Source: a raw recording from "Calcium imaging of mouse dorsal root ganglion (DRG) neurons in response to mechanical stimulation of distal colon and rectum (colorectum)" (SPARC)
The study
Colorectum, spinal nerves and DRGs were removed together and kept in warm Krebs solution. Colorectal endings were stimulated by distension (15 and 60 mmHg), by mucosal shear, then by chemicals, while whole ganglia were imaged to characterise and locate the responding neurons.

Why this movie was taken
It is one of many recordings across ganglia, animals and stimuli. It shows the T12 DRG of a male mouse, 20.7 weeks, zymosan group (treatment not explained in the record). VGLUT2 sensory neurons express GCaMP6f, brighter when calcium rises. The stimulus, inferred from the file name, is probably graded distension; onset times are not recorded. Top: widefield fluorescence, reduced in size. Bottom: the same field aligned, showing each spot's rise over baseline relative to its surroundings (black none, white 4%), lightly smoothed in space and time. It hides field-wide changes; focus shifts, movement or drifting debris can also light it up, and rings or crescents are probably dust. 175 frames, 0 to 34.8 s, about 0.2 s apart; one frame in 12 kept, so brief events can be missed. Scale unknown. Only a small share of the neurons serve the colon, and the recording may be uneventful.

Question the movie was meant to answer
Do any neurons in this ganglion change their calcium signal during the recording, and if so which, when and for how long?

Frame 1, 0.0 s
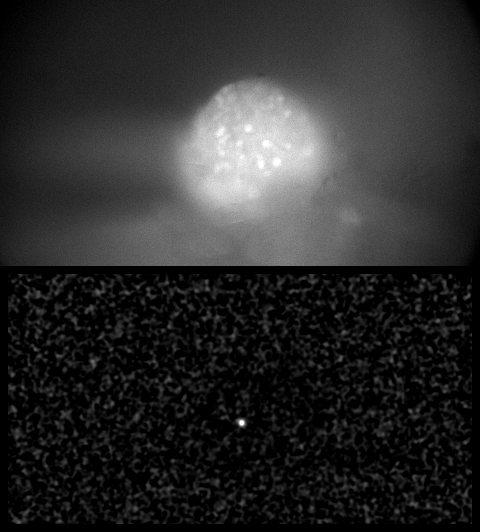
This is a whole dorsal root ganglion, packed with the cell bodies of sensory neurons whose axons run from the body's tissues to the spinal cord. A colonic afferent normally turns wall stretch into action potentials through mechanically gated channels in its endings. When spikes reach the soma, voltage-gated calcium channels open, and GCaMP6f brightens as it binds the calcium. It then dims over roughly a second or so as pumps and stores clear the ion. Distension, probably the stimulus here, tests which of these VGLUT2 neurons carry colorectal signals; in mice, T12 lies within the thoracolumbar supply to the colon.

Dozens of somata stand out from the ganglion's hazy glow, but their steady brightness mainly reflects how much sensor each holds, its resting calcium and its depth, so a bright cell need not be firing. One neuron differs: a small soma near the middle of the ganglion is already well above its own baseline, while its neighbours stay within noise. Its compact, cell-sized signal coincides with a visible soma, which favours real calcium entry over dust or movement. Its rise began before the recording, so it could be spontaneous firing or a response already under way; one frame cannot tell.

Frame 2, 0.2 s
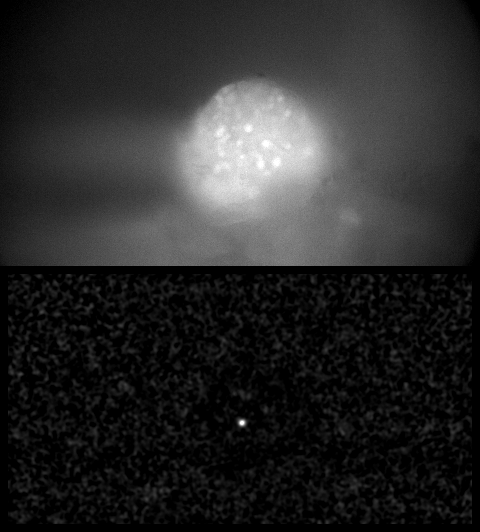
The same small mid-ganglion neuron still holds raised calcium, and no other neuron has joined it. Its signal stays compact and in place over its soma, at or near the top of the display range, so a modest further rise or early decline would not show. Persistence over 0.2 s is expected even if firing has already stopped, because GCaMP6f and the soma's calcium clearance both outlast the spikes, and light smoothing in time also links neighbouring frames. It therefore cannot separate continued firing from the tail of an earlier burst.

The surrounding somata show only faint, shifting flicker no stronger than that outside the ganglion, which argues against synchronous activation of many neurons at this moment. Activity confined to one cell would suit either a sparse colonic afferent or a spontaneously active neuron of another target; the coming seconds of decay or renewed rise should be more informative.

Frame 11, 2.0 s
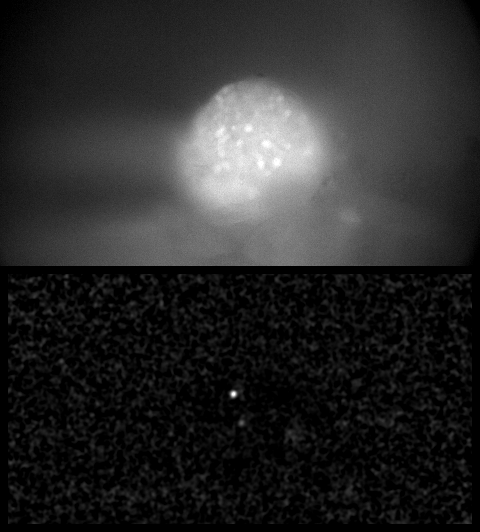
The first neuron is clearing its calcium while a second one starts to load. The mid-ganglion soma dims steadily from 0.4 s, with no renewed rise, halving in about 1 s and keeping only a faint residue by 2.0 s. A burst that had ended or slowed sharply would leave this tail, as pumps and stores remove calcium and GCaMP6f releases it.

The second neuron is an equally small soma about seven of its own widths away. After a barely resolvable trace near 0.4 s, which could be a stray spike or noise, it emerges around 1.4 s and reaches the top of the display range by 2.0 s. It now also stands out in the raw fluorescence, where it was hardly visible before, so this is probably spike-driven calcium entry. Smoothing in time may make its onset look slightly early.

The staggered timing suggests separate spike trains rather than one shared volley. It would suit afferents with different stretch thresholds, or unrelated spontaneous firing. A faint, diffuse patch elsewhere in the ganglion is too broad to assign to one neuron.

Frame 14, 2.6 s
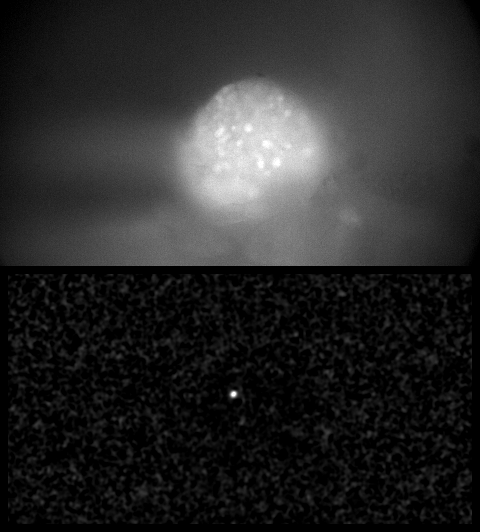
The second neuron holds its calcium load while the first is close to clearing its own. The second soma stays at the top of the display range from 2.0 to 2.6 s, and its raw fluorescence, which is not clipped, holds about 6% above baseline throughout. With no decline visible after 0.6 s, and half of a load lost in about a second in the neighbouring cell, continued or repeated firing seems likelier than a single early spike. Slow sensor release and smoothing could account for part of the plateau.

The mid-ganglion neuron is faint but still resolvable at 2.6 s, without a second rise. Its decline over more than two seconds fits clearance after a burst, perhaps slowed by a few late spikes.

The diffuse patch is clearest around 2.2 s and has gone by 2.6 s. It is several times wider than a responding soma, and the ganglion does not move measurably meanwhile, so a deep, out-of-focus neuron is likelier than a tissue shift, though it remains unassigned. No other soma has joined, so clear activity is still sparse.

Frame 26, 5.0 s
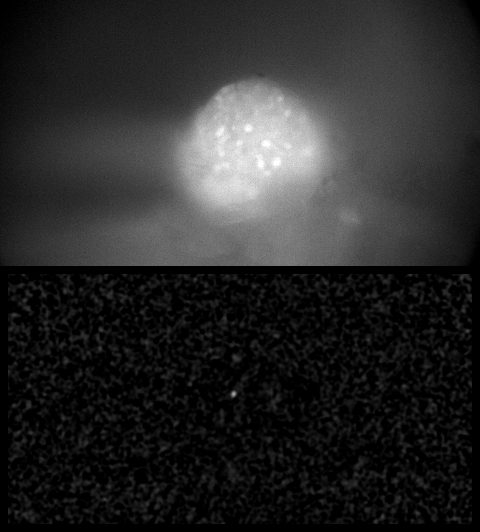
The second neuron has passed its peak and is now clearing its calcium, so its firing has probably stopped or slowed sharply. The soma stays at the top of the display range to about 4.2 s, but its raw fluorescence shows the course beneath: it climbs from about 6% above baseline near 2 s to about 8% at 3.0 to 3.4 s, then falls to 2 to 3% by 5.0 s, when the cell again almost merges into the ganglion's glow. It is still above baseline, so extrusion, uptake into stores and GCaMP6f unbinding are incomplete.

Calcium thus went on building for about 2 s after the 1.4 s onset. One brief, strong burst would have peaked early and then decayed, so a spike train lasting roughly 2 s is the better reading, and the smooth fall so far shows no second rise.

The mid-ganglion neuron shows no new response, and the faint patches elsewhere are too weak to count as activity. The second cell's train could reflect a slowly adapting afferent or a spontaneous burst; without stimulus timing, neither is favoured.

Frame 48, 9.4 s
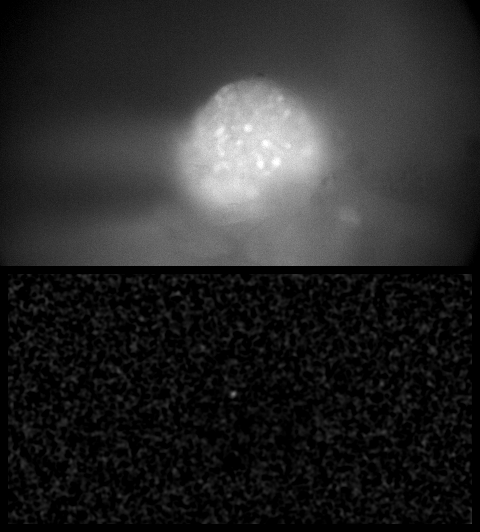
The second neuron finishes clearing its calcium, then begins a new load, so it has probably fired again. Its fall pauses between about 5.4 and 6.2 s, with a slight rise near 6.0 s that a late spike or two could give, then resumes and is lost in the flicker by 7.2 s. The soma stays silent through 8.4 s, reappears faintly at 8.6 s and is clear by 9.4 s, at about a third of its first peak. This rise takes most of a second, which suggests a few spread-out spikes rather than a single one.

Because calcium returned to baseline first, this is a fresh entry rather than a lingering tail. Recurrence about 7 s after the first onset would suit intermittent spontaneous bursting, but also an afferent responding to a new pressure step or a contraction of the gut wall. Contractions would need a bath that permits them: in a closely related mouse preparation the Krebs solution contained nifedipine [PMC6513768], which normally suppresses gut muscle.

The mid-ganglion neuron remains quiet. Broad, faint patches along and inside the ganglion's edge between about 5.2 and 8.2 s are not soma-shaped and begin as the ganglion shifts slightly, so tissue movement or focus shift explains them better than firing.

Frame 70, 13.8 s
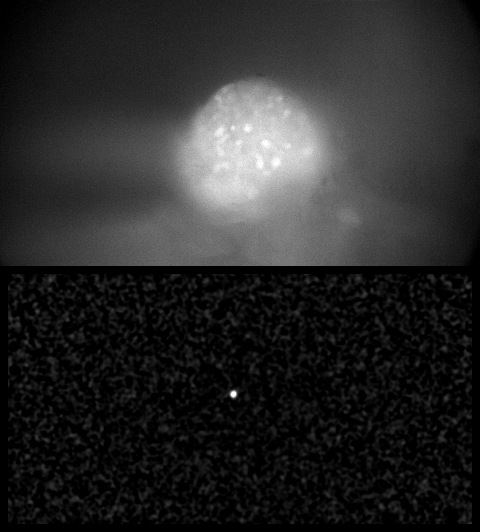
The second neuron clears its small calcium rise quickly, rests for about 2 s, then loads strongly again, so it is probably firing in separate bursts of unequal strength. The small load peaks at 9.6 s, at about a third of the first response, and is lost in the flicker by about 10.6 s, so it lasted some 2 s in all and probably reflects only a few spikes. The soma then stays silent through 12.4 s.

The new load is already clear at 12.6 s and saturates the display by 13.4 s; by 13.8 s the soma again stands out in the raw fluorescence, close to 9% above baseline, suggesting a longer or faster spike train. Onsets near 1.4, 8.6 and 12.6 s are unevenly spaced, about 7 and then 4 s apart, which argues against a regular pacemaker or evenly timed pressure steps. It fits irregular spontaneous bursting, or endings driven by gut-wall contractions if the bath permits them. A single sustained response to steady distension is less likely.

The mid-ganglion neuron stays silent, and no other soma joins.

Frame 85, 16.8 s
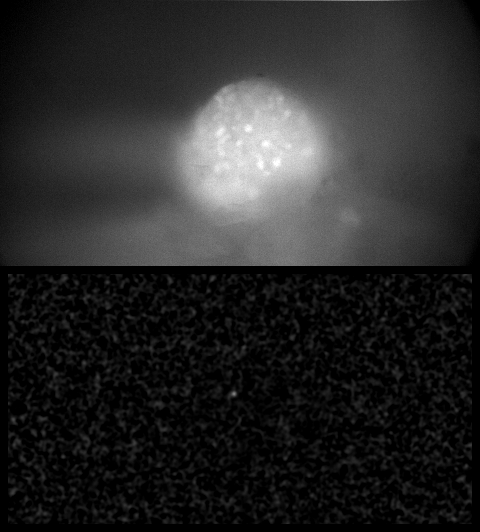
The second neuron has ended its second strong response and is clearing calcium again. Its soma stays at or near the top of the display range through 15.0 s, falls clearly by 15.6 s and is faint by 16.0 s. By 16.8 s it no longer stands out in the raw fluorescence, although a small calcium residue remains. The saturated phase lasts about 1.6 s, against just over 2 s in the first response, but the raw peak is at least as high, near 9% against 8%, so this spike train was probably shorter rather than weaker.

Clearance is interrupted: the soma brightens again from 16.0 to 16.4 s, then dims. This rebound is small but well clear of the flicker and keeps the soma's compact shape, so a few late spikes probably caused it.

A faint, broad patch toward the side of the ganglion appears at 14.4, 15.8 and 16.4 s and fades between. The ganglion shifts slightly near 16.4 s but lies still at 15.8 s, so movement does not explain every appearance and a deep, blurred neuron is plausible. The mid-ganglion neuron stays quiet, so clear activity remains confined to one cell.

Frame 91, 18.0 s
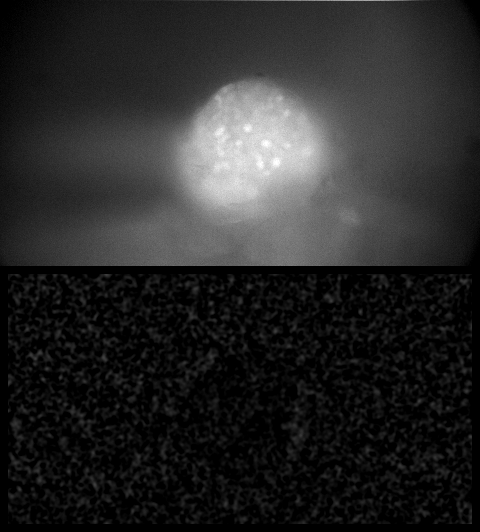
The second neuron has finished clearing the calcium from its second strong response, so detectable activity in the two responding cells has ceased for now. Its residue shrinks through 17.0 and 17.2 s, is barely visible at 17.4 s and is lost in the flicker by 17.6 to 17.8 s. The soma is thus back near baseline about 5 s after the 12.6 s onset, compared with nearly 6 s for the first response, which fits a somewhat shorter spike train even with its late spikes. There is no further rebound during this final decline.

The broad patch at the ganglion's side returns, clearest at 17.6 to 17.8 s and weaker by 18.0 s, when a faint band also appears near the opposite edge. The ganglion moves sideways by a fraction of a soma's width at about 18.0 s, which accounts for the band. The side patch is already clear before that step, so a deep, out-of-focus neuron beneath it remains possible. The mid-ganglion neuron remains quiet.

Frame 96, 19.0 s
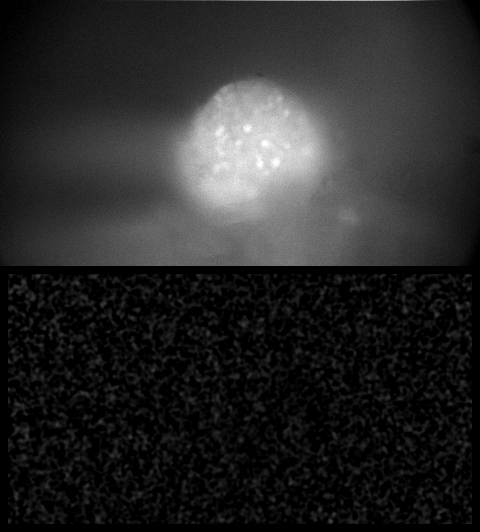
The ganglion stays quiet: neither neuron that was active earlier shows new calcium entry, and no other soma joins. The second neuron has now been within the flicker since about 17.7 s. That is still shorter than its earlier pause between about 10.6 and 12.4 s, so it may simply be between bursts and cannot yet be said to have stopped responding. Single spikes could also pass unseen, because their small calcium rises may not exceed the flicker or may fall between the kept frames.

The side patch shrinks to a faint spot by 18.4 s and is gone by 18.6 s, while the band near the opposite edge fades over the same period. The ganglion settles into its slightly shifted position by about 18.4 s, so the band is probably movement. The side patch began before the shift, so movement explains it less well, and a deep neuron clearing calcium remains possible.

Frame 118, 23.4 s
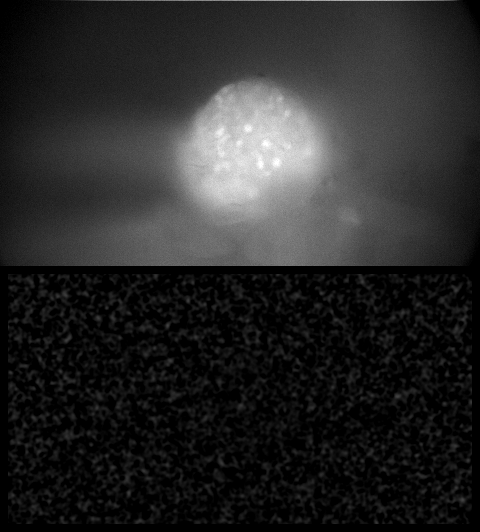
The two earlier responders remain quiet, with no clear new calcium load in either. The second neuron has now gone about 6 s without clear calcium entry, and over 10 s since its last strong onset at 12.6 s, longer than the 7 s separating its first two onsets. A bare flicker over its soma near 19.4 s is too weak to count. Its bursting has therefore paused or stopped, perhaps because its drive has ended or its endings have adapted; irregular spontaneous firing with a long gap fits equally well. Another strong burst is unlikely to have been missed, since this cell's large loads halve in about a second and stay visible for several, but one or a few spikes could have been.

The side patch returns from about 22.6 to 23.0 s, peaking at 22.8 s above the flicker. It is broad, several times wider than a responding soma, and recurs at nearly the same place as before. The ganglion also shifts slightly near 22.7 s, so movement may contribute, but the repeated location suits a deep, out-of-focus neuron firing briefly. The other somata keep their steady brightness, so no wider recruitment is evident.

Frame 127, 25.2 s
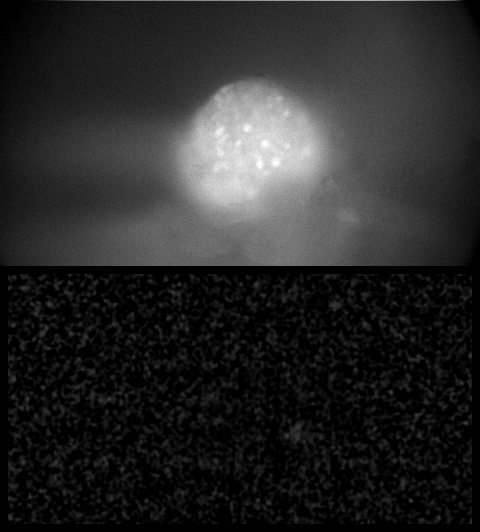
Both neurons that loaded calcium earlier stay at rest, and no sharply focused soma shows a clear new response. The second neuron has now gone about 7.5 s without clear entry, roughly as long as the gap between its first two onsets. Its drive has probably lapsed or its endings have adapted, though an irregular spontaneous burster could pause this long, and one or a few spikes could still go unseen.

The only change is a faint, broad patch toward the ganglion's side, emerging at 25.0 s and clearer at 25.2 s, where similar patches came and went before. It is several times wider than the compact somatic responses and far weaker. The ganglion moves slightly near 24.6 s, just before, but it is steady again while the patch rises, so movement alone explains it poorly. A deep, blurred neuron is now the likelier source: in another recording of this ganglion, at a different focal level, a neuron within about a soma's width of this site shows clear calcium responses. The patch is still too weak to be scored as a response here.

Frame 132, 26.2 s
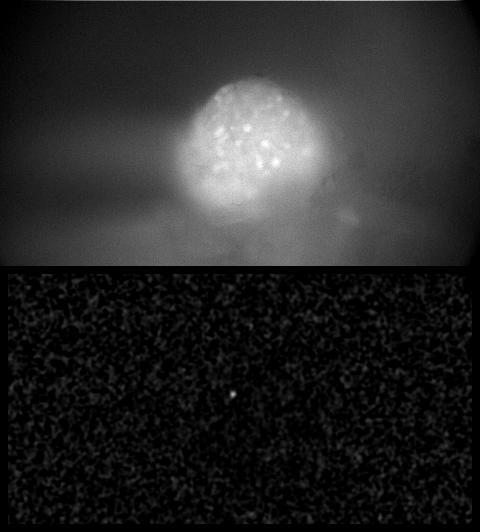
The second neuron has probably started to load calcium again, ending a silence of more than 8 s. A compact, soma-sized rise is no more than a hint at 25.6 to 25.8 s, emerges at 26.0 s and is well above the flicker by 26.2 s, where a small soma also becomes just discernible in the raw fluorescence. Its position and faint resting glow suit the second neuron. Nearby somata do not change with it, so spike-driven calcium entry is likelier than a focus shift. The signal is still below the display limit, so this could be a few spikes or the start of a larger burst.

Onsets near 1.4, 8.6, 12.6 and now 26.0 s reinforce irregular, repeated firing, at intervals of about 7, 4 and 13 s that match no even series of pressure steps. The earlier silence was therefore a pause, not lasting adaptation or loss of drive. Spontaneous bursting and, if the bath permits them, intermittent gut-wall contractions both remain possible.

The broad side patch fades by 25.6 s, before this rise, so the two are probably unrelated. The mid-ganglion neuron shows no clear response.

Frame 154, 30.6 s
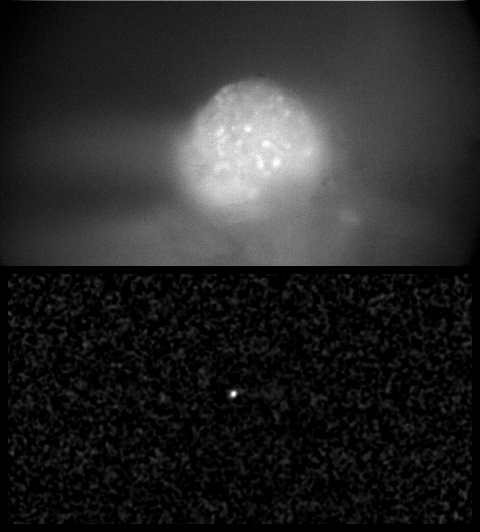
The second neuron adds calcium in two steps, so its firing has probably continued and intensified. Its soma holds a moderate load from 26.2 to 27.6 s, rising slowly, then reaches the display limit by 28.0 s. The moderate load is sustained for well over a second, while this cell otherwise halves its calcium in about that time, so it probably needed continued sparse spikes rather than one early spike. The further climb from 27.6 to 28.8 s suggests a faster spike train or a second burst arriving before the first load had cleared.

Calcium peaks at 28.8 to 29.2 s, when the raw signal is close to 9% above baseline, as high as any earlier response. It falls to about 5% by 30.2 s, then pauses or rises slightly to 30.6 s, so clearance has overtaken entry but a few spikes probably still arrive. With nearly 3 s at the display limit, this is the longest strong phase so far, although its total duration does not yet exceed that of the first response. A stepwise build-up would suit growing wall tension acting on a colonic ending, but also clustered spontaneous bursts. The mid-ganglion neuron and other somata show no clear response.

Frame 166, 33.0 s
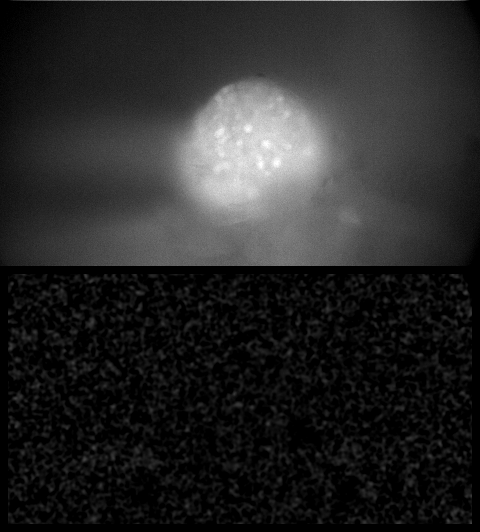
The second neuron clears the calcium from its longest response, so its firing has probably stopped or fallen to a few spikes. Its soma is still close to the display limit at 31.0 s, then dims steadily, leaves only a trace by 32.6 s and is nearly lost in the flicker at 33.0 s, when it also merges back into the ganglion's glow in the raw fluorescence. Calcium was thus detectably raised for about 7 s from the 26.0 s onset, longer than the nearly 6 s of the first response.

The smooth final fall, with no rebound, fits pumps, stores and GCaMP6f unbinding working with little new entry. Calcium halves in roughly a second, much as in the mid-ganglion neuron after its burst, so the longer tails after this cell's first two strong responses were probably stretched by late spikes.

The mid-ganglion neuron and other somata stay quiet. A faint, broad patch from about 32.2 s lies beyond the ganglion's edge, so it is not a responding soma.

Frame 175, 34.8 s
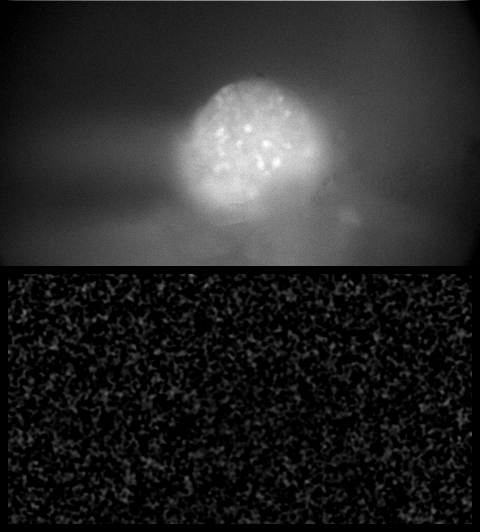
The ganglion ends the recording at rest: the second neuron stays within the flicker after clearing its longest calcium load, and neither the mid-ganglion neuron nor any other soma shows clear new entry. The slightly stronger flicker at 34.8 s covers the tissue-free surround too, so it is noise, probably from less smoothing at the end of the record. A faint spot at the ganglion's blurred edge rises and fades between about 33.2 and 33.8 s; it is too weak and marginal to assign to a neuron. The quiet lasts under 2 s, well within this cell's earlier pauses, so its bursting may not be over.

Over the whole movie, two neurons changed clearly. The mid-ganglion cell was already active at the start and cleared by about 3 s. The second cell responded at about 1.4–7.2, 8.6–10.6, 12.6–17.6 and 26–33.2 s. Broad patches recurring at the ganglion's side were probably in part a deeper, out-of-focus neuron. Such sparse, irregular firing suits spontaneous bursting, or a colonic afferent driven by intermittent wall tension; without stimulus times, neither cell can be called distension-sensitive.

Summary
A dorsal root ganglion houses sensory neuron somata. Spikes reaching a soma normally open voltage-gated calcium channels, GCaMP6f brightens as it binds the calcium, and the signal fades as pumps and stores clear it. Here the focused layer of the ganglion was nearly silent except for two small somata about seven soma widths apart. The mid-ganglion neuron was already loaded at 0.0 s, lost half its signal in about a second and was near baseline by 3 s, without firing detectably again. The second neuron loaded calcium four times: strongly at about 1.4–7.2 s, weakly at 8.6–10.6 s, strongly at 12.6–17.6 s, and longest at 26–33.2 s, when its calcium rose in two steps. Its three strong peaks were similar, about 8 to 9% above baseline in the raw fluorescence, and the weak one about a third of that. It returned to baseline between events, so these were probably separate spike trains. Dozens of other somata, many brighter at rest, showed no clear response, and the ganglion ended quiet at 34.8 s. A faint, broad patch recurred at the ganglion's side (around 2.2, 17.8, 22.8 and 25.2 s). Small tissue shifts accompany some appearances but not those at 2.2 and 25.2 s, so it was probably at least partly a deeper, blurred neuron.

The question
Yes, two neurons clearly changed their calcium signal. The mid-ganglion cell was active from before 0.0 s to about 3 s (0.0–2.6 s frames). The second cell was active at about 1.4–7.2, 8.6–10.6, 12.6–17.6 and 26–33.2 s (best seen at 2.0–5.0, 9.4, 13.8 and 28.4–31.0 s). A third, deep neuron at the ganglion's side is possible but unproven. The movie answers which, when and how long clearly for strong responses, but only partly overall. The first onset precedes the recording, and smoothing, skipped frames and the single focal plane blur timing and could hide a few spikes or weak, deep neurons. Without stimulus times, it cannot show that distension, or even the colon, drove either cell.

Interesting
1. The second neuron fired in unequal episodes at irregular intervals (about 7, 4 and 13 s), unlike an even series of pressure steps. A soma at the same place was also active at the start of a separate recording of this ganglion labelled as mucosal shear, then silent for most of it. This could mean spontaneous bursting, perhaps zymosan-related sensitisation, or an afferent answering several stimuli. Gut-wall contractions are possible only if the bath allows them; a closely related preparation used nifedipine [PMC6513768]. The repetition is fairly certain; its cause is not. Record colonic pressure simultaneously, then cut the nerve and compare with untreated mice.

2. The second soma was hardly visible at rest, while the brightest somata stayed unresponsive. Low resting calcium or little sensor could explain this, and selecting bright cells would miss such neurons. In a recording at another focal level, a neuron near the side patch was clearly active and the second neuron appeared as a broad blur, so one plane also misses active cells. I am confident of the first observation in this cell only. Compare resting brightness with responses to high potassium across the ganglion, at several depths.

3. The second neuron began loading as its neighbour cleared. In other work, colonic inflammation increases gap-junction coupling among the satellite glia around different DRG neurons and makes the neurons more excitable [PMC4602093]. Coupling here is a weak guess: the overlap occurred once, and the second cell later fired alone, as it did in the shear recording. Test with repeated recordings, gap-junction blockers and single-cell stimulation.

